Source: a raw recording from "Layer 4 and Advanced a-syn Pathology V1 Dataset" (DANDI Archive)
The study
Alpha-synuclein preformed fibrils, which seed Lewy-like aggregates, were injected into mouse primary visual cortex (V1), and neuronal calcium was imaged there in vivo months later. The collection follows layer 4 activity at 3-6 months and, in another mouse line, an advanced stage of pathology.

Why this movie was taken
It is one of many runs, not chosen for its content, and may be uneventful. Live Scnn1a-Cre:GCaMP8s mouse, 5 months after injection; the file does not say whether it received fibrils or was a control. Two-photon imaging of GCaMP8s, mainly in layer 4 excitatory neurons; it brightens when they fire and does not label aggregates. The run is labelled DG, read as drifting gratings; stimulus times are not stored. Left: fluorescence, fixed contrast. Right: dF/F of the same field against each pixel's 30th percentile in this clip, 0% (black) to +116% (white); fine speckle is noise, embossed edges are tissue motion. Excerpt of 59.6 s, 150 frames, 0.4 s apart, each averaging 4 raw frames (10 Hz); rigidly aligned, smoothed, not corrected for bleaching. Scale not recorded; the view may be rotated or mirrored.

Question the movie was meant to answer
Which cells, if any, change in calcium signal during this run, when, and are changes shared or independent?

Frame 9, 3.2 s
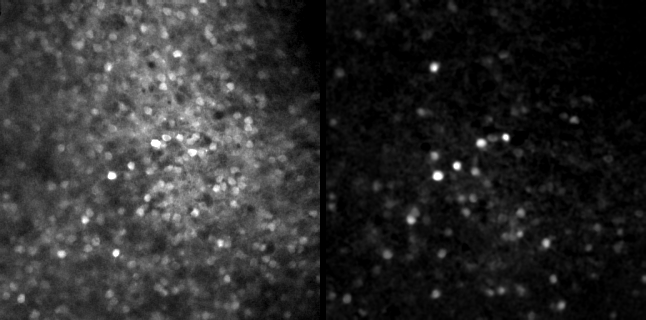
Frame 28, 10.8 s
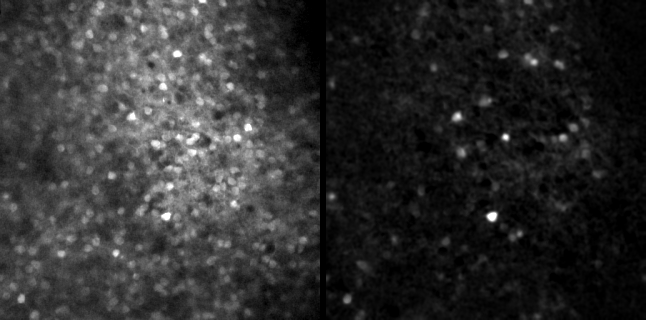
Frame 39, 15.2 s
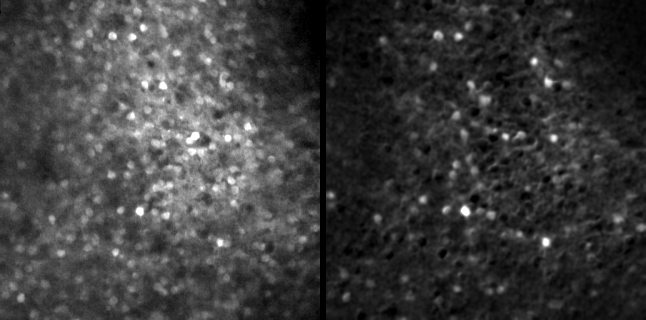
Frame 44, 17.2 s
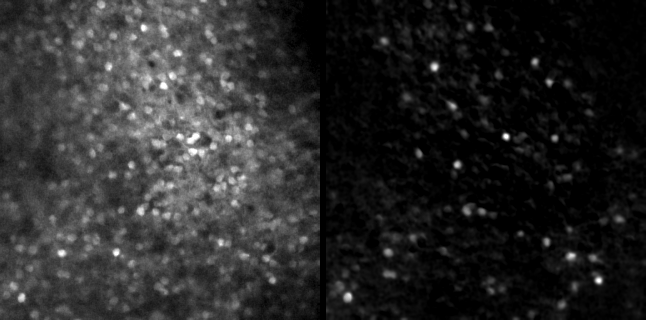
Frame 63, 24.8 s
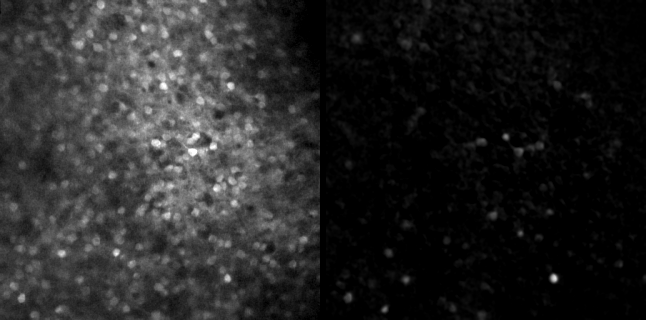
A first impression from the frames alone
Shared volleys seem to fall on a roughly 4 s rhythm, with weaker events about half a cycle later. Seen: the noted volleys or neuropil rises lie near 2, 6, 10, 14, 22, 25-26, 30, 34.8, 38.4, 42.4, 46.4, 50.4, 54.0 and 58.4-58.8 s. Most intervals are 3.6-4.8 s, and the slot near 18 s is missing, during the decline into the lull. Several other events fall about midway, near 8, 16, 44.4, 48.4-48.8, 52.0-52.4 and 56.4-56.8 s. Established knowledge: gratings are normally shown in fixed trial cycles, and V1 can respond at both stimulus onset and offset. Inference: the movie may contain a recoverable stimulus clock although none is stored, with the midway events as offset responses or a second stimulus phase. Against this, the times come from subjective event calls, events are frequent enough for chance matches, and slow arousal or up-state-like fluctuations can also recur every few seconds.

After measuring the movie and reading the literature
Active cell group changes every four seconds
In all three grating-labelled clips of one mouse the set of active visual cortex neurons turns over on a steady 4-second beat, probably set by the unrecorded visual stimulus, but the same test finds no such beat in clips of two other grating-labelled mice, and the brightness surges first noticed do not show it by themselves.

First, what is missing and what went against the claim. No stimulus times, no spontaneous run of this mouse and no full-length run were available, so the cause cannot be tested directly. The measure that finds a clock in all three clips of mouse 1998 fails in both other grating-labelled mice (0 of 2).

Layer 4 of visual cortex should follow a visual stimulus, so a run without stored times may still carry its clock. The reader suspected one from shared brightenings about every 4 s. Those are real: 13 of 14 match neuropil peaks. Their regularity is mostly selection from 25 peaks, and pooled neuropil shows no excess at 4 s (autocorrelation 0.02; power p 0.39). By the reader's own refutation test the pooled claim fails in this clip.

The clock appears when one asks which cells are active. The active pattern turns over with a period of 3.95-4.00 s, beyond all 200 surrogates over all periods tested, for four window lengths and with or without neuropil subtraction. Phase agrees between clip halves, cell halves and field sides. It is not a switch in every cycle: 11 of 15 cycles contain a strong one, and 10 of 24 sufficiently active cells are individually locked. The listed volleys centre about 0.3 s after the switch phase, so the reader was largely picking out clock times.

The other two clips of this mouse repeat it, and at 6 months even pooled neuropil beats at 4 s. The spontaneous clip, from another mouse, has none (0 of 19 cells locked). Mouse 1302 offers only hints: a 4.0 s pattern comb and a 2.0 s neuropil rhythm. Mouse 1004 offers almost nothing. Fitted periods of 3.97 to 4.04 s have bootstrap intervals that do not all overlap, and only the two 5-month runs share phase from run start, which is weak evidence.

Averaging four raw frames, alignment and excerpting were alike in all movies, and three of six lack the clock, so processing is an unlikely source. In-plane motion has little 4 s component; axial motion is untested.

A stimulus cycle of about 4 s is the best explanation for this mouse, about 80% likely, and it is inferred. A rhythm peculiar to this animal remains possible, about 13%. Two onset lobes per cycle may be onset and offset responses, or two stimuli; this is undecided.

Grating-locked V1 responses are well known; the nearest paper opened is PMC5519560. What is left is a practical note for this archive: a probable stimulus period can be read from cell identity in one mouse. It says nothing about synuclein, as treatment is unknown.

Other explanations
1. Intrinsic or behavioural rhythm peculiar to this mouse (arousal, up-state-like, rhythmic movement): about 13%. For: 3 of 3 clips from one mouse but 0 of 2 other grating mice pass; no own-mouse spontaneous control; no behaviour record. Against: near-identical period a month apart and phase coherence over 60 s, unusual for such rhythms; spontaneous clip 0 of 1.
2. Selective event calling: explains most of the apparent regularity of the listed volleys (14 of 25 peaks). Not the ensemble clock, which was measured without those calls.
3. Motion, focus or light artefact: about 3%. Against: little 4 s in-plane motion, and fluctuations scale with fluorescence. Axial motion untested.
4. Acquisition, 4-frame averaging, alignment or excerpting: about 2%. The movies were prepared alike, yet 3 of 6 lack the clock; averaging to 0.4 s cannot make a 4 s period, though aliasing of a rhythm faster than 1.25 Hz is not strictly excluded. The choice of excerpt was not based on content.
5. Chance from choosing the ensemble measure after pooled traces failed: about 2%. Against: family-wise 0 of 200 in all 8 variants in each of 3 clips.
6. Within the stimulus account, the true cycle is 2 or 8 s: about 20%. 8 s folds no better than 4 s; 1302 favours 2 s.

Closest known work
PMC5519560 (opened, passages), nearest: layer 2/3 mouse V1, gratings of 0.5-0.6 s with 1.5 s grey; neuropil strongly stimulus-modulated and more reliable than somata. Same: V1 calcium under a fixed grating cycle. Differs: known times, other layer; here pattern identity shows the clock and pooled neuropil does not in 2 of the 3 clips. What is left as new is only the dataset-specific point that a likely stimulus period can be recovered without stored times in one mouse.
PMC6971207 (opened, passages): V1 imaging including Scnn1a layer 4 cells, 3 s gratings, 5 s grey. Same cell class; different timing and question.
PMC7092962 (opened, passages): strong grating responses in layer 4; 6.5 s gratings after 13 s blank.
PMC8643497 (opened, passages): fibril-seeded mice, somatosensory layer 2/3, raised activity and synchrony; no gratings in the passages read.
PMC9981605 (not opened; abstract): sequences of gratings in V1.

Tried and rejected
Pooled neuropil and mean soma spectrum and autocorrelation: no 4 s peak here, although the same code finds it in rec_16239389 (positive control). 8 s cycle: no better than 4 s. Recurrence of the same ensemble at 12-52 s lags, which would reveal stimulus order: nothing above VAR surrogates, no clear repeats in epoch pairs. Multivariate phase randomisation keeps any 4 s line in the data, so it is a weak null: main 0 of 200, but p 0.040 and 0.060 in rec_16239385 and rec_16239389. Per-cell phase consistency in rec_16239385: p 0.073. First versus second lobe cell rises: correlation -0.21, biased by rise-then-decay, not used. Monitor light and in-plane motion: not supported. Not possible: full 10 Hz run, own-mouse spontaneous run, stimulus log.

